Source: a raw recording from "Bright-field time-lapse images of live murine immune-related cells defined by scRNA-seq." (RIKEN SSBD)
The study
The depositors filmed single live mouse cells without labels, then isolated each with an automated cell picker and assigned its type by single-cell RNA sequencing. One set covers three cell lines (T cell, leukemia, hematopoietic progenitor); the other covers primary blood CD4+ T, CD8+ T and B cells.

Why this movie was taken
It is one of many recordings collected to pair a cell's bright-field appearance over time with its sequencing-defined type; it was not chosen for any event. This cell was assigned to the leukemia line; the lines were probably imaged as a mixture (inferred from the file name). Single panel, greyscale transmitted light, one focal plane, Nikon Ti2-E, 20x objective. Brightness is optical contrast and depends on focus; there is no reporter. 30 frames, 1 min apart, 0 to 29 min. The field is a 32 x 32 µm crop, enlarged 4x to 0.08 µm per pixel, with fixed contrast. The crop appears re-centred on the cell in each frame, so travel across the dish cannot be read. No treatment, stimulus or control is recorded; medium, temperature and substrate are unknown. No structure is labelled.

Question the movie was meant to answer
No specific question is recorded; descriptively, what are the cell's shape, outline and internal texture, and do they change over 29 min?

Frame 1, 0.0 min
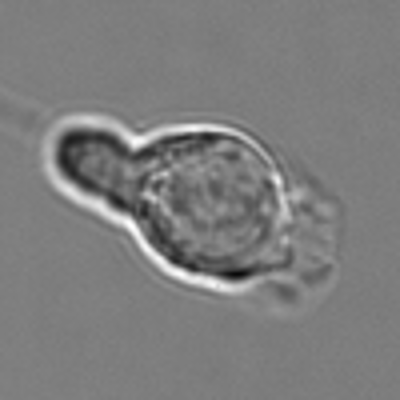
This is a single mouse leukemia-line cell, caught in the polarised shape of a crawling leukocyte. A thin, ruffled sheet, probably a lamellipodium, spreads about 4 µm from one side of the body. At the opposite pole, a constricted neck leads to a thick, blunt knob that resembles a uropod, the contractile rear. In other leukocytes, Rac and Arp2/3-driven actin assembly pushes the front sheet out, while RhoA and myosin II squeeze the rear and pull the nucleus along. The sheet's low contrast means it is thin and probably lies against the substrate, whereas the bright-edged knob is thick and rounded.

The nucleus probably fills most of the roughly 12 µm body, leaving a narrow rim of cytoplasm, as expected of a blast-like cell. Small refractile granules gather between it and the neck, where migrating T cells keep the centrosome and most microtubules (PMC2808253); none can be identified here without labels. A faint strand beyond the knob could be a retraction fibre or tether still attached behind it.

The cell looks alive, with a continuous, sharply defined margin. One frame cannot prove migration. The recording asks whether this front-rear axis persists, turns or collapses over 29 minutes without any recorded stimulus; a knob that pinched off or was reabsorbed would weaken the uropod reading.

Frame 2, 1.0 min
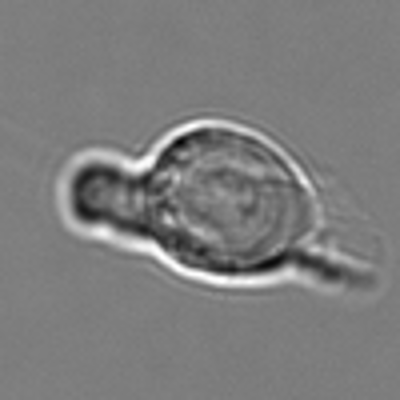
The cell keeps its front-rear axis but rebuilds its front within a minute. The broad ruffled sheet has given way to a narrow, dense arm about 7 µm long on one flank, with only a very faint, streaked veil beside it. The arm extends from where the sheet already had thick ruffles, so actin assembly has probably become concentrated there; the sheet folding or rolling up along that edge would look much the same.

The body tapers toward this front, and smooth curved contours, probably the nuclear edge, lie close behind it. Forward squeezing by rear myosin II could produce this shape, though no force is visible. The granules stay between nucleus and neck, so internal polarity has held while the front changed.

The knob remains joined by its neck, slightly shorter, and has swung roughly 20° into line with the body. That fits a trailing uropod being pulled along. The strand behind it has nearly vanished, through release or loss of focus.

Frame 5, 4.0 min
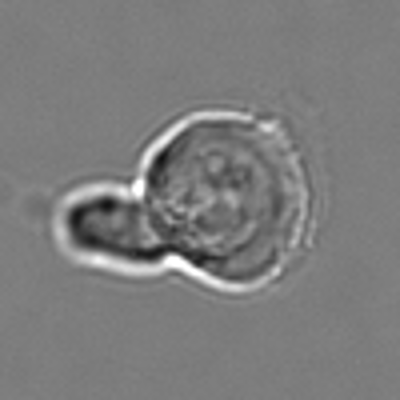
The cell surges forward and falls back while it discards its narrow front arm and rebuilds a broad leading edge. Measured against the faint fixed background, its centre advances front first by about 12 µm to 2 min and 14 µm more to 3 min, then lies about 16 µm back toward its tail by 4 min. Migrating T cells average 13–17 µm per minute (PMC2994845), so crawling could explain the advance. Lost front adhesion, with the strand behind the knob pulling, could explain the return, although moving fluid might also carry a weakly attached cell.

The arm shrinks to a stub by 2 min and is gone by 3 min, as the tapered body rounds up. A thin veil then reaches about 4 µm from the flank away from the old arm, with small dense ruffles where it meets the body. By 4 min that veil has mostly gone, and a textured crescent caps the front. Rac and Arp2/3-driven actin bursts that shift around the front, followed by retrograde flow or folding, would explain this turnover. The arm was therefore transient, not a stable new front.

The knob never pinches off or shrinks away, and granules remain near its neck, supporting a uropod. Its junction with the body now has sharper clefts, probably from local myosin II tension or the body bulging around it. A faint smudge stays behind the knob, so the earlier tether may have gone out of focus rather than released.

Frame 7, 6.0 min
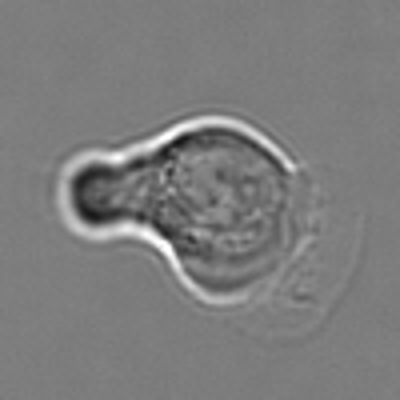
The cell stretches and relaxes along its existing axis while its front switches from a narrow arm back to a broad sheet. At 5 min the body is drawn into a spindle, with a dense arm about 5 µm long on one front flank and a faint veil beside it. By 6 min the arm is gone, the body has rounded, and a very thin sheet fans out about 5 µm from the opposite side of the front, carrying only a small ridge and fold. Arm and sheet have now each formed more than once, so the front probably alternates between spreading and folding or bundling its actin as protrusion shifts sideways.

The rear deforms too but persists. The sharp clefts open into a smooth taper at 5 min, and granular cytoplasm extends into the neck; a gentler waist then returns. That reversibility argues against a fixed constriction, although front traction and relaxed myosin II tension could both open the neck.

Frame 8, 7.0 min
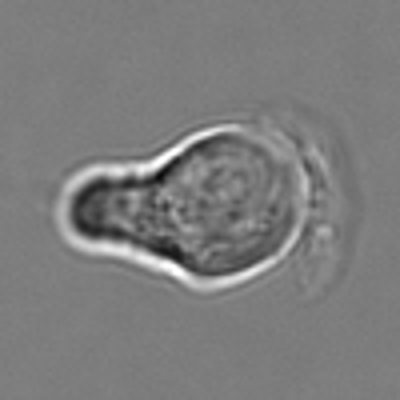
The cell moves its leading edge back onto its long axis while its rear neck fills out. The sheet that fanned from one flank at 6 min is now a thin crescent reaching about 4 µm ahead and wrapping most of the front, with dense ruffles near the body. Actin assembly has probably shifted sideways along the front again, while the older flank sheet withdrew or folded, though one-minute sampling cannot separate these. This time the sheet gave way to another sheet, so a narrow arm is not an obligatory next step.

The body narrows by about 2 µm, and the knob and neck merge into a thick, blunt tail with only a slight waist. Granules spread farther into it, so cytoplasm probably moved rearward as the body was squeezed; relaxed myosin II tension at the neck could also admit it. The probable nucleus stays in front, preserving internal polarity. The uropod is therefore a continuous, deformable part of the cell.

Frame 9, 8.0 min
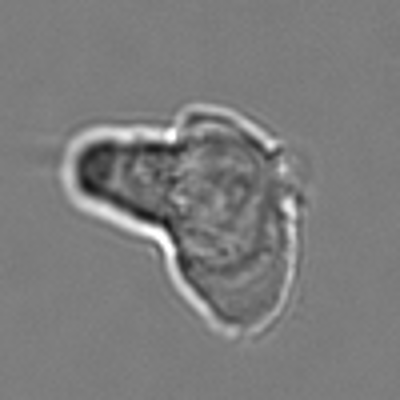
The cell replaces its thin leading sheet with two thicker lobes that bulge from opposite flanks, so its front now appears split. The larger lobe reaches about 5 µm past a curved internal boundary, probably the nuclear edge or the limit of the organelle-rich cytoplasm, and holds smooth, nearly granule-free material. The smaller one meets the tail at an abrupt notch. Between them, only small dense ruffles remain of the crescent, which probably withdrew or folded.

Smooth outlines and clear contents suggest cytoplasm pushed by pressure into weaker cortex, as in blebbing leukocytes, but broad actin-driven pseudopods would look similar at one-minute sampling. The body widens from about 13 to 18 µm with fainter edges at the lobes, so flattening onto the substrate may contribute.

The uropod keeps its blunt tip and granules, so rear identity survives even as the front divides. Faint strands again trail behind it, favouring tethers that drifted out of focus, though new ones could have formed.

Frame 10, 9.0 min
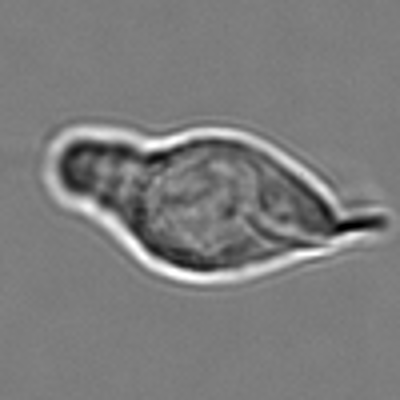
The cell resolves its split front by drawing both lobes in, gathering itself into a single tapered point and moving that way. In one minute its centre advances about 8 µm against the fixed background, the body narrows from about 18 to 12 µm, and the cell lengthens from about 20 to 27 µm. A dense arm about 4 µm long extends from the tip. The front moves farther than the tail, so the cell stretches as it advances. The competing lobes were therefore transient; cortical myosin II contraction, loss of adhesion, or both could have withdrawn them. The stronger edge contrast suggests that the flattened body has become thicker again.

Curved seams run from just ahead of the rounded, probable nucleus to the arm's base. They look like creases, which favours a front folding or rolling into the arm over a wholly new actin spike. Similar arms stood out at 1 and 5 min, so spreading and gathering may alternate, but three examples do not establish a rhythm.

The notch smooths away and a gentle waist returns at the uropod, whose granules remain packed behind the nucleus. The rear is thus reshaped without losing its identity.

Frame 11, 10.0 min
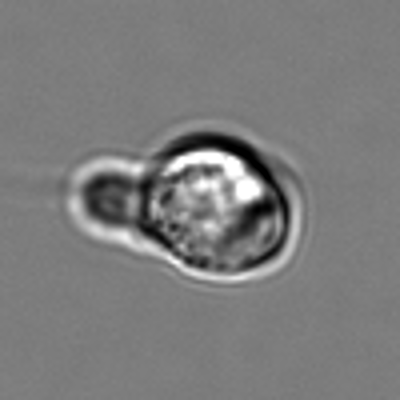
The cell draws its rear up to its front and rounds, while its uropod keeps its identity. Within a minute the arm disappears, total length falls from about 27 to 18 µm, and the tapered body becomes a nearly circular mass about 12 µm across. This is not a backward recoil. Against the fixed background the front edge lies about 5 µm farther out, while the tail tip has moved about 13 µm forward. If its volume held steady, the smaller footprint means a taller cell. One flank now acts like a strong lens, with its edge contrast reversed, while the knob looks much as before, so the body has probably lifted or tilted out of focus rather than the whole field defocusing.

Release of the rear, with myosin II pulling the tail forward and shrinking the cortex, would explain so fast a change; loss of front adhesion may also have let the arm fold in. An oblique dark band across the front could be the withdrawn arm or a fold, though refraction through the thicker body could imitate one.

The knob shortens, regains a sharper neck and looks less granular, while granules line the adjacent body rim; cytoplasm may have moved forward. A faint strand again trails from the knob, so the rear may still be tethered even as it moves. The intact outline gives no sign of death.

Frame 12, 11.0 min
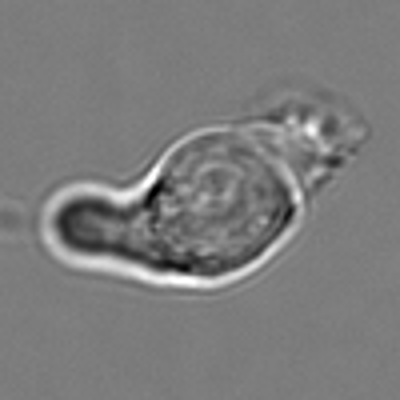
The cell reverses its rounding within a minute and pushes out a new front, so the 10 min rounding was a brief loss of spreading, not the end of polarity. Its length returns from about 18 to 27 µm. Against the fixed background the front reaches about 12 µm farther while the tail tip moves less than 1 µm. A thin, heavily ruffled lamella extends about 6 µm from the flank that was strongly refractive before, at an angle to the tail. Renewed Rac and Arp2/3-driven actin assembly probably drives it; the dense spots and ridges suggest folds lifting off the substrate or weak adhesion.

The body loses its lens-like contrast and shows fine texture again. With a larger footprint, it has probably flattened and settled back, although a focus shift could contribute. Curved lines inside fit a nucleus and perhaps a nucleolus, but diffraction can also make rings.

The uropod lengthens from about 6 to 9 µm and its neck opens, with granules reaching into its base. Forward traction against a rear held nearly in place would stretch it this way, as would cytoplasm squeezed rearward. A faint shape beyond it may be the tether.

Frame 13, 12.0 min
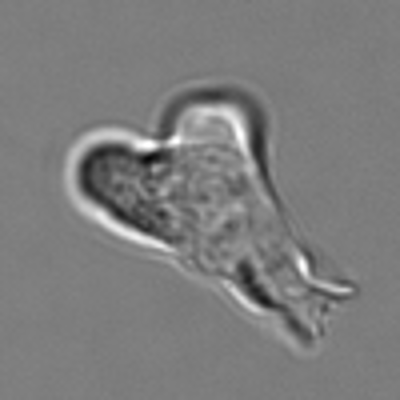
The cell is carried about 36 µm back along its tail axis within one minute, and at the same time swings its front by roughly 70° and bulges a separate lobe from the flank. That is far faster than the 13–17 µm per minute at which T cells crawl (PMC2994845). Release of the front while an elastic tether pulled the rear is therefore the likeliest cause, although moving fluid cannot be excluded.

The lamella of 11 min is gone; a broad, tapering extension now ends in two dense arms with fine ruffles between them, which look like rolled edges of one sheet. The tail turns only about 25°, so whole-cell rotation alone is unlikely to explain the swing; actin assembly has probably moved around the front.

The lobe rises about 4 µm beside the tail, smooth and nearly granule-free beyond a sharp, straight line. That line could be old cortex still holding organelles back, making a bleb more likely here than for the 8 min lobes, though an actin-rich pseudopod remains possible. Its reversed edge contrast suggests it is raised out of focus.

The uropod widens into the body and fills with granules, leaving a notch only beside the lobe, so its neck has probably relaxed. The inner rings have vanished, making the 11 min nuclear reading less secure.

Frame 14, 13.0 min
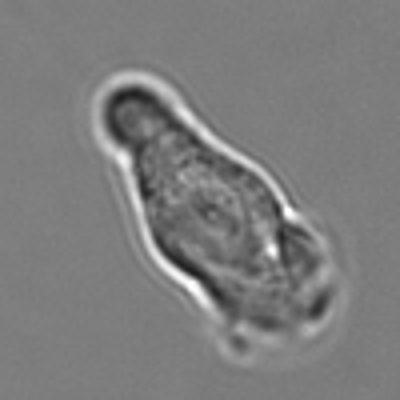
The cell moves about 13 µm broadly toward its new front, draws in its side lobe and straightens, bringing its tail into line. The front advances about 17 µm against the fixed background and the tail tip only about 7 µm. The front axis shifts only about 10°, while the tail swings about 35°, as expected if the rear is dragged round behind the front. Cortical myosin II contraction probably helped absorb the lobe and squeeze the body into a smooth pin shape, about 11 µm wide. The lobe may instead have merged into the tail, since one-minute sampling hides the route.

The two dense arms have shortened into a blunt, ruffled front, with a rounded bud about 2 µm across on one flank and a clefted fold on the other. Folding or retraction of the old sheet would explain this, although the bud could be a bleb.

The uropod narrows to about 5 µm and its tip looks nearly granule-free; most granules now lie between it and an oval contour enclosing a small central spot. Those fit a nucleus and nucleolus, partly restoring the 11 min reading.

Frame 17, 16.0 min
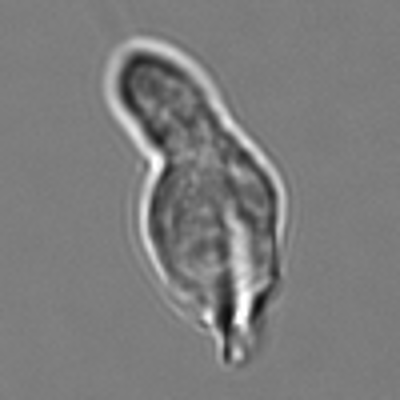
The cell spreads a new front, gathers it into a single fold and advances, with intermediate steps that strengthen the earlier folding idea. Its centre moves about 4 µm in each of the first two minutes, then about 12 µm toward the pointed front by 16 min. At 14 min a very thin veil fans about 5 µm ahead of a rounded body, beside one dense spike. By 15 min ridges converge across a triangular web and only a faint veil remains. By 16 min the front is a narrow point, and a straight crease runs about 12 µm from it back over the body. Retrograde actin flow and myosin II contraction could draw a weakly attached sheet together this way, although a groove pressed into the body or a stiff actin bundle would look similar.

The uropod neck tightens sharply at 15 min, then widens as the body narrows. Granules now fill a longer, thicker tail. In that last minute the front moves about 16 µm and the tail tip about 8 µm, so forward traction against a lagging rear could draw cytoplasm into the tail, as could squeezing of the body. A faint strand behind the tail again suggests a tether. The central spot of 13 min does not persist, so calling it a nucleolus was insecure.

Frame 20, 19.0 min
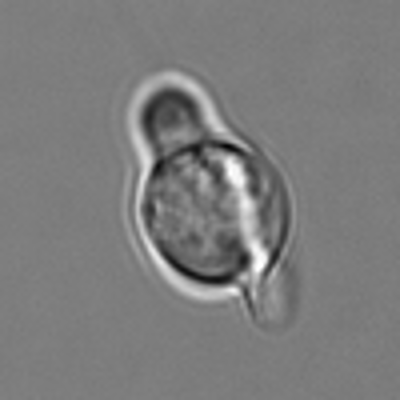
The cell squeezes its rear, rounds its body, and keeps making and folding thin front sheets. Between 16 and 17 min the long, granular tail shrinks to a clear knob about 4 µm wide on a sharp neck, while the body swells and fills with granules. Cytoplasm was therefore probably driven forward, reversing the earlier rearward flow; uropod myosin II contraction is the likely cause. The tether behind the knob also stands out more at 17 min, perhaps because it is taut or in better focus.

A ruffled sheet at 17 min becomes a narrow spike at 18 min, with a crease reaching nearly to the neck. By 19 min a new veil extends about 4 µm from the front flank, while a crease still crosses the body. Because the crease vanished at 17 min and now reaches so far back, front folding alone explains it poorly; a ridge or groove in the upper surface is plausible. The sharp arc across the neck side suggests a taller, nearly spherical body, though a focus shift could sharpen it.

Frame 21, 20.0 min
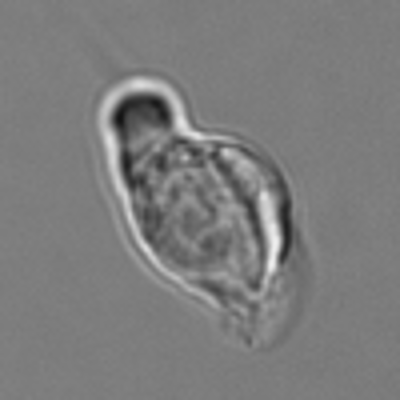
The cell slides about 11 µm backward, tail first, while it relaxes from its near-spherical shape and spreads its front again. A broad sheet therefore need not pull the cell forward: the front probably grips weakly, and tension from the strand behind the tail could draw the cell back, unless fluid moves it. The body becomes a tapered oval, and the veil broadens from about 4 to 7 µm, wrapping the tip and part of one flank, with small dense ruffles near its base. Renewed actin assembly probably widens the sheet while the ruffles mark parts that fold or lift. The sharp arc across the neck side has faded and fine internal contours reappear, as expected if the body flattens, although refocusing could contribute.

The crease moves toward the flank and bends, now bordering a smooth strip about 2–3 µm wide beside the granular body. That favours a fold or clear cytoplasmic lobe pressed against the body over a stiff, straight actin bundle.

The uropod keeps its width, but its neck opens on one side while a notch remains on the other. Granules gather at its base, and a faint strand trails behind it, so the rear may still be tethered.

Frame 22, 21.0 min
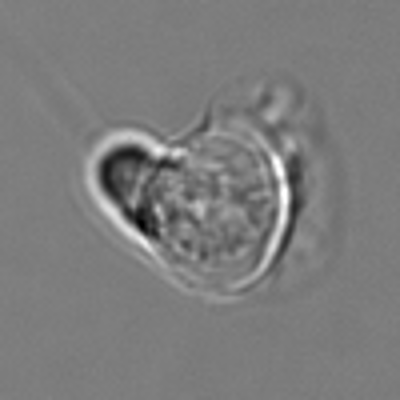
The cell slides a further 9 µm or so toward its tail, opens a new leading sheet along its flank and turns its rear the same way. The veil at the tip is gone. A thin lamella about 4 µm wide now curves around the adjacent side, shifting the front by roughly 70°, while the uropod swings about 40° the same way. Allowing for that turn, the lamella occupies the flank that held the smooth strip and crease, both now gone. The strip was therefore probably a folded sheet or clear lobe that spread out, helped by new Rac- and Arp2/3-driven actin assembly. A thick ruffle near the lamella's rear corner and a short spike at its edge suggest that part of it is still folded or lifted.

The body rounds up and granules spread through it, while the uropod stays compact and its tip stays clear. The strand behind it changes direction by less than 10° as the uropod turns, favouring a tether anchored outside the cell, although no attachment point is visible. The continued slide toward the strand is what tension in such a tether would produce.

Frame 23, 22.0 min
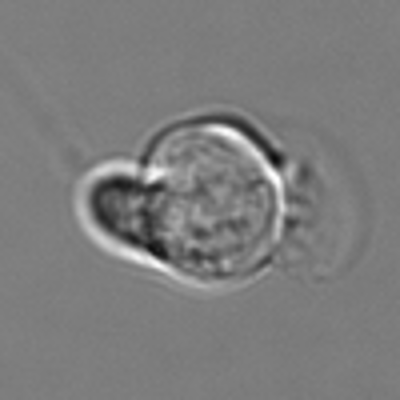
The cell narrows its curved flank sheet into one broad fan directly opposite the uropod, restoring a straight front-rear axis. The lamella lengthens from about 4 to 7 µm and has a smooth outer rim, while its rear corner, with the thick ruffle and spike, disappears. Actin assembly probably continues at the new front as the side portion retracts or folds into the body. Small dense ruffles remain only at the fan's base, suggesting that most of the sheet lies flat.

The flank that lost its sheet is now smooth and rounded, with reversed edge contrast, so it has probably lifted off the substrate. A bleb is less likely, because fine texture reaches almost to its edge.

The uropod swings about 20° into line with the fan and regains granular texture, suggesting that some cytoplasm moved back into it. The faint strand keeps nearly its old direction and now meets the uropod's side rather than its tip, further supporting an outside anchor.

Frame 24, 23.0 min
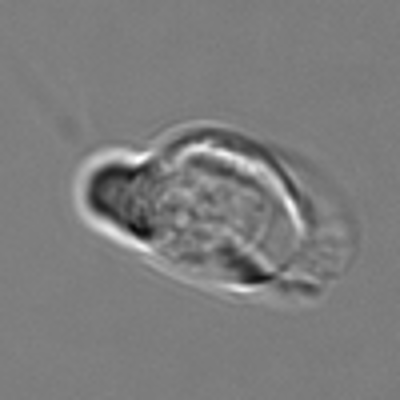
The cell gathers its broad fan toward one corner and stretches into a tapered body, again pairing a shrinking sheet with a dense arm. The fan shortens from about 7 to 4 µm, while an arm about 4 µm long appears at the corner away from the lifted flank, turning the front by roughly 20°. A crease runs back from the arm's base into the body, supporting the folding idea; retrograde actin flow and myosin II contraction could both draw the sheet in, though a new actin bundle remains possible.

A smooth strip about 2 µm wide now lines the lifted flank, outside the granular body. It weakens my argument against a bleb there, but a folded sheet or a sloping, raised edge would look similar.

The notch at the uropod opens into a broad taper with fine granules, so its neck has probably relaxed or been stretched by front traction. The faint strand keeps its direction, still consistent with an outside anchor.

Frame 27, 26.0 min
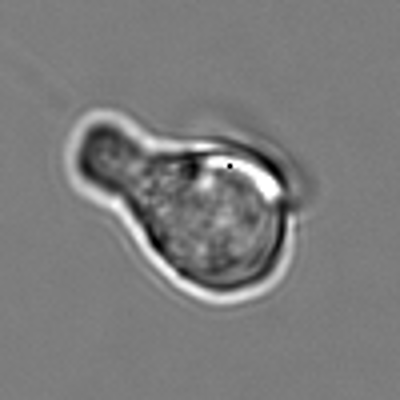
The cell spreads a new front, shifts it sideways twice and surges forward, ending rounded with only a narrow sheet on one flank. At 24 min it stretches from about 22 to at least 27 µm, with a dense arm on one side of the front and a curled veil on the other. By 25 min the broadest part of a thin fan lies about 60° away, beside the other flank, with a fainter strip on the near side. By 26 min that fan has gone and the cell is about 19 µm long. A very thin veil, only about 2–3 µm deep, lines the opposite, intensely refractive flank, so protrusion has shifted again rather than stopped.

The shortening is not a backward recoil. The centre moves about 12 µm toward the side where the fan lay, and the tail tip follows by about 9 µm. Rear contraction with cortical myosin II tension could gather the body this way. The refractive flank has probably lifted; the black dot within it is likely pixel overflow.

At 24 min the smooth strip opens into a clear flap and blister, then disappears by 25 min, favouring a folded sheet or bleb over a merely sloping edge. A round contour, probably the nucleus, stands out then. The uropod lengthens into a cylinder, then shortens as granules collect at its base. The strand behind it persists faintly.

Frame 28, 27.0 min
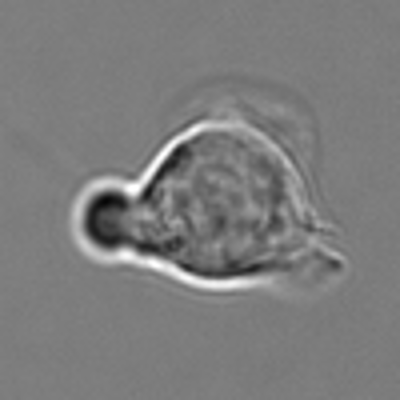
The cell falls back about 10 µm toward its tail within a minute, yet spreads on two sides while it squeezes its rear. The very thin veil on the flank that was strongly refractive at 26 min widens from about 2–3 to 4 µm, and that flank's reversed edge contrast has gone. The flank has therefore probably settled back as actin assembly pushed the sheet farther out along the substrate. Opposite the uropod, a small web with a dense arm and a finer spike extends about 4 µm. It is probably a second, partly folded sheet, so the front is briefly divided again, as at 8 min.

The uropod rounds into a nearly clear knob with a sharp notch on one side, while granules lie in its neck and the adjacent body. Myosin II contraction probably drove cytoplasm forward, as at 17 min. The uropod also swings about 35° into line with the web, yet the faint strand turns less than 10°, again favouring an outside anchor. Tension in that strand could have drawn the cell back, although moving fluid could do the same.

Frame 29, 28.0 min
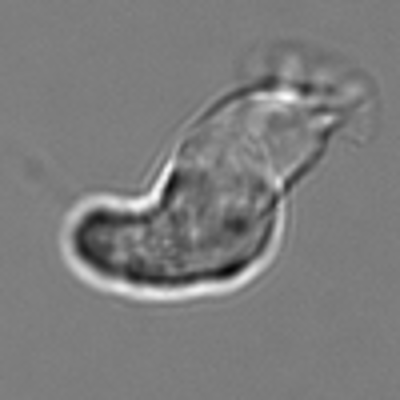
The cell resolves its divided front by committing to the side of the flank veil, and stretches from about 22 to 28 µm. The opposite web and arm have gone, while a broad lobe with a ruffled veil at its tip now points between the two former fronts. Actin assembly probably consolidated there as the losing sheet withdrew or folded.

The lobe is smooth and nearly granule-free beyond a sharp line and side notch, like the 12 min lobe. Pressure pushing clear cytoplasm past the old cortex would explain this, but the ruffled tip suggests that actin-driven protrusion also contributes. Its reversed edge contrast probably means that it is raised or lies at a different focal level.

The uropod's clear knob merges into a broad, granular tail as its neck opens, so cytoplasm probably moved rearward again while the body narrowed. The tail still points roughly 45° off the new front axis, leaving the cell bent: the front has turned before the rear. The faint strand barely changes direction, again favouring an outside anchor.

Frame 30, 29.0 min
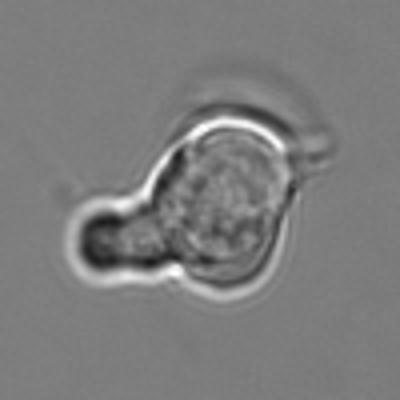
The cell draws its long lobe back into the body and squeezes its rear, while a thin sheet still spreads ahead. Its length falls from about 28 to 22 µm, and the lobe, sharp internal line and side notch all go. Calling this lobe a commitment at 28 min was too strong, because it lasted less than a minute more. The cell instead slips about 5 µm toward its tail. A smooth veil now reaches about 4 µm from the rounded body, with a bud or folded remnant about 3 µm long at one corner. The strongly refractive edge behind the veil suggests that cortical tension has made the body taller while actin keeps the sheet flat.

Granules refill the body, and the tail regains a clear tip and a sharp notch at its base, so myosin II probably pushed cytoplasm forward again. The tail barely turns, leaving it misaligned with the veil. A faint smudge still lies behind it.

Over 29 min, the front is repeatedly rebuilt and redirected while the uropod deforms but persists. The cell travels, but on a short leash: it surges 25–35 µm from its starting area and comes back, ending only about 9 µm from where it began. It therefore keeps its polarity without a stable leading edge or lasting progress.

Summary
This mouse leukemia-line cell behaves like a polarised leukocyte with a lasting rear, a disposable front and a short leash. It begins with a ruffled sheet opposite a knob-like uropod (0 min). It then rebuilds the front almost every minute as a thin sheet (6, 22 min), a dense arm (1, 5, 9 min) or paired lobes (8 min). Rac- and Arp2/3-driven actin assembly probably extends the sheets, while retrograde flow and myosin II gather or withdraw them. The front also moves around the cell, by about 70° at 12 and 21 min, and the tail often realigns with it (13, 22 min).

Measured against the faint fixed background, the cell surges away three times by about 25–35 µm (to 3, 11 and 18 min), up to 14 µm per minute, and once more briefly (26 min). Each time it comes back toward its tail, once by about 36 µm within a minute (12 min) and once over several minutes (20–22 min). It ends only about 9 µm from its start. Twice it shortens and rounds while advancing, as the tail catches up (10, 26 min), then falls back.

The uropod switches between a clear, necked knob (17, 27 min) and a broad, granular tail (16, 28 min), as if cytoplasm were moved back and forth. It never detaches or disappears. No molecule or force was measured, so these mechanisms are inferred from other leukocytes.

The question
The movie answers the descriptive question clearly for shape and outline, but only partly for texture. The cell is an asymmetric body, usually about 11–13 µm wide, with a blunt tail and a thin, changing front. Its length varies from about 18 µm (10 min) to 28 µm (28 min). The frames at 0, 8, 13, 22 and 29 min show that this plan persists while the outline changes.

Granules usually gather between body and tail, but also spread through either. A nuclear contour appears intermittently, and focus or cell height could account for much of that. This behaviour does not by itself mark the leukemia line: another cell of that line stayed round and almost still for 29 min, and a progenitor-line cell also carried a necked knob.

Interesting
1. The front may fold as well as retract. Sheets give way to dense arms, with creases behind them at 9, 16 and 23 min. Weak adhesion could let myosin II gather the sheet, and would explain how the cell can slide backward with its front spread (20 min). I am moderately confident; new actin bundles could look similar. Imaging F-actin and membrane in 3D every few seconds, on more and less adhesive substrates, would separate these.

2. Cytoplasm may shuttle between body and uropod. The tail clears as granules fill the body (16–17 and 26–27 min), then refills (27–28 min). Uropod contraction could drive this, but stretching against a lagging rear could also fill the tail (16 min). I am moderately confident about granule movement, less about its cause. Myosin II imaging, volume measurements and local inhibition would test it.

3. The tail is probably tethered outside the cell and pulls it back. From 20 to 29 min the strand's successive positions point to one fixed place roughly 10–25 µm behind the tail, within about 1 µm, although the uropod swings 35–40° (21, 27 min). Migrating T cells that cannot release rear integrin adhesions trail thin anchored extensions (PMC2994845). I am fairly confident of an outside anchor, less that it causes the returns, because no attachment is in view and moving fluid could shift a weakly attached cell. Membrane labelling in a wider field and laser cutting of the strand would test it.

